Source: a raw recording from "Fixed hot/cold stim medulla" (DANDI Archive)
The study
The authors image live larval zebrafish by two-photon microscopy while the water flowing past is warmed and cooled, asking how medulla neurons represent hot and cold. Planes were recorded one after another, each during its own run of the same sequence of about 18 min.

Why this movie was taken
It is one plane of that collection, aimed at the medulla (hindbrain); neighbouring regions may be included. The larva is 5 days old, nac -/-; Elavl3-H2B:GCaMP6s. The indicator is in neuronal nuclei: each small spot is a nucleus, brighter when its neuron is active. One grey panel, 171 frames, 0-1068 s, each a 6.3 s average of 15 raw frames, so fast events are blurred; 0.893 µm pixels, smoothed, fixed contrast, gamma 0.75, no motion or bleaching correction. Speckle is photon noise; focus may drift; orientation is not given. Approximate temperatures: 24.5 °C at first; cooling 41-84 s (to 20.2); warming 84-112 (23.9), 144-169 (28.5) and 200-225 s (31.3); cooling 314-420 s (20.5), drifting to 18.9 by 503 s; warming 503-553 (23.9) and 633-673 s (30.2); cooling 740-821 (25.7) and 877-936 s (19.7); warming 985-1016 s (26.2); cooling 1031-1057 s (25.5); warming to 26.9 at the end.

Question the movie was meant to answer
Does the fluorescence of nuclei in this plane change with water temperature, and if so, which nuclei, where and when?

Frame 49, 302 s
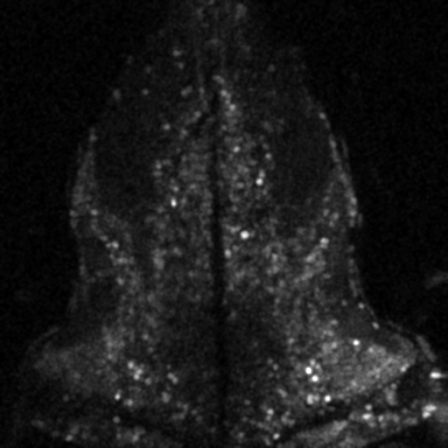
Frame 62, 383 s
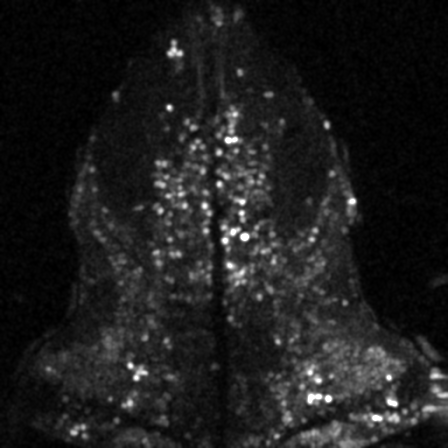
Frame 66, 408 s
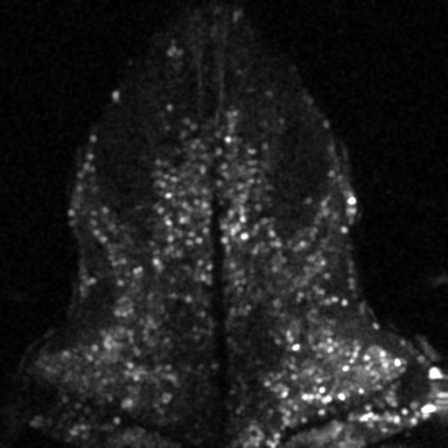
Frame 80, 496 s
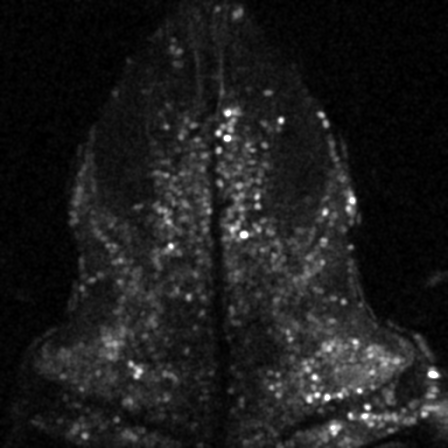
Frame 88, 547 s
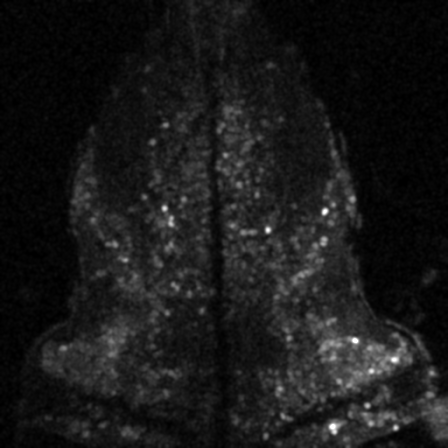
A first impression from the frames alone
Bilateral cooling response that seems to need water below about 22-23 °C and fades while the water stays cold. Both flared regions rise in all three deep coolings and stay near baseline when cooling stops at 25.7 °C. In the second cooling most of the ramp passes before they rise at 408 s, yet by 496 s most of the gain is gone although the water is colder. Neither pure cold level nor pure cooling rate predicts this. Falling temperature below a set level, or cold detection with adaptation, would. By the listed temperatures the deep coolings run at roughly 0.1 °C/s and the ineffective one at about half that, so level and rate are not separated here. Arousal provoked by cold is a rival.

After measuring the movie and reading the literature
Fish brain cells signal cooling mainly when cold
In three larval zebrafish, many nerve cells on both sides of the imaged hindbrain field brightened when falling water temperature passed below about 20-24 °C, responded little to similar cooling in warmer water, and mostly faded within about a minute while the water stayed cold.

A larval fish takes on the temperature of its water. Cooling from 31 °C moves it toward comfort; the same fall from 24 °C leads into cold. The first reader suspected that neurons in two flared regions respect this difference, and that their response fades in steady cold.

What is seen holds. Both flares rise in all three deep coolings and barely when cooling stops at 25.7 °C, and the second response falls to about a quarter of its peak in colder water. Of 48 flare nuclei chosen only by the first cooling, 36 are weaker in the warm part of the second ramp than at the same delay in the third, 34 prefer the third cooling to the ineffective one at least twofold, and 40 fade; 27 do all three.

The main movie confounds level with rate. Fish 85 and 92 separate them: 45 s into a faster but warmer ramp the flares gain 0.08 and 0.01, against 1.20-1.56 in slower but colder coolings. All three tests are passed by 59/85 and 82/94 selected flare nuclei. In both fish the response also falls at a steady 18 °C, with half-falls of 25 s, longer than those of spontaneous nuclear events or rewarming.

Several results limit this. Plane 8 of fish 62 does not show it (0/7) and plane 11 only partly (17/35), so three of five opened movies repeat it clearly. Fish 85 shows a small response to the ineffective cooling. About half of all cold-responsive nuclei in the main field are not gated, and cold responses are widespread, columns included. A simple squared response to recent temperature fall predicts held-out data about as well as a gated one in five of six recordings, failing badly only in fish 85. The case for a gate therefore rests on the matched-time comparison, not on model fits.

Arousal is the main rival. Column and flare means covary outside the cold in four recordings, and the columns share much of the gate. Column activity predicts only about a quarter to a third of the second flare response in the four clear recordings, but it is a poor proxy and no tail record exists. Cause, receptor and circuit are untested.

Drift, saturation, averaging and contrast do not explain it. Passive brightening of cell-poor tissue in the cold is real, and may account for much of what remains late in the hold.

The principle is known: mouse lamina I neurons adapt to held cold, yet scale with end temperature (PMC8374708). What is left as new is the pattern in larval fish under slow whole-body cooling; I found no report of that. The deciding experiment is equal ramps from several start temperatures with tail recording.

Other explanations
1. Cold-evoked arousal or swimming, 0.3. For: outside cold, raw column and flare means correlate 0.80, 0.87, 0.68 and 0.67 in the main movie, plane 14, fish 85 and 92 (-0.12 and -0.67 in planes 11 and 8); the column mean itself shows low second-ramp and higher first/third values at matched time in five of six recordings. Against: the column relation outside cold predicts only 0.13 of 0.58 (main), 0.20 of 0.70 (plane 14), 0.65 of 1.77 (fish 85) and 0.71 of 2.79 (fish 92) of the second flare response. The column is only a proxy and an arousal state could act nonlinearly.
2. Ungated but supralinear response to temperature change, 0.1. Squared high-pass against gated high-pass, held-out R2: 0.66/0.68, 0.71/0.65, 0.82/0.81, 0.65/0.52, 0.18/0.84, 0.80/0.76 (main, planes 14, 11, 8, fish 85, 92). Contradicted by the matched-time test in five of six recordings, only marginally in plane 11.
3. Desensitisation by preceding heat, 0.1: the history-gated model is worse in 5 of 6, but both warm-start ramps follow long hot holds.
4. Pure cooling rate, below 0.03, or pure level, below 0.05.
5. Artefact, below 0.05. Cell-poor tissue rises in the cold in every recording measured (five of six), e.g. main 0.22, 0.18, 0.14 in the three coolings, and stays at 0.19 at 478-496 s; in fish 92 it is partly transient (0.44 to 0.22), far below the flare change of 3.45. It may explain much of the late residue. y shift stays within about 1 px, correlation with temperature -0.22.
6. Pathological cold surge (PMC8996001), 0.05: here graded, repeated, and fading in the cold.

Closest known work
Nearest: PMC8374708 (opened), mouse lamina I projection neurons. Same: cooling responses decline when cold is held, and size and recruitment follow end temperature irrespective of amount of change; mean threshold 23 ± 5 °C. Differs: spinal cord, paw stimulus, seconds-long ramps of 0.2-2.5 °C/s. Left as new: the same pattern in larval fish hindbrain-field nuclei during slow whole-body cooling (about 0.1 °C/s).
PMC8996001 (opened), larval zebrafish: cooling to 11 °C causes a calcium surge in pretectum and hindbrain, read as possibly spreading depolarisation. Same animal and region; much colder, and no gate or adaptation test in the passages read.
PMC4558426 (opened), ant cold cells that signal change and adapt to steady temperature; no such low-temperature gate in the passages read.
PMC9831669 and PMC1087877: abstracts only, general background.

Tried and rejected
Pure level, pure rate and linear high-pass models. Fourth-power high-pass: fails in five of six. Model comparison as proof of a gate: withdrawn, since squared high-pass does about as well. Stable single-cell thresholds: second-third correlation of half-rise temperature -0.16 to 0.40 in flares. Drift and saturation. Selection bias: repeated on nuclei chosen by the first cooling only. The 6.3 s averaging, 1.3 px smoothing and fixed contrast cannot create responses lasting tens of seconds that differ between trials; they can blur onset by a frame or two and mix neighbouring nuclei, so per-cell counts are approximate. Guessed paper ids were unavailable or unrelated.

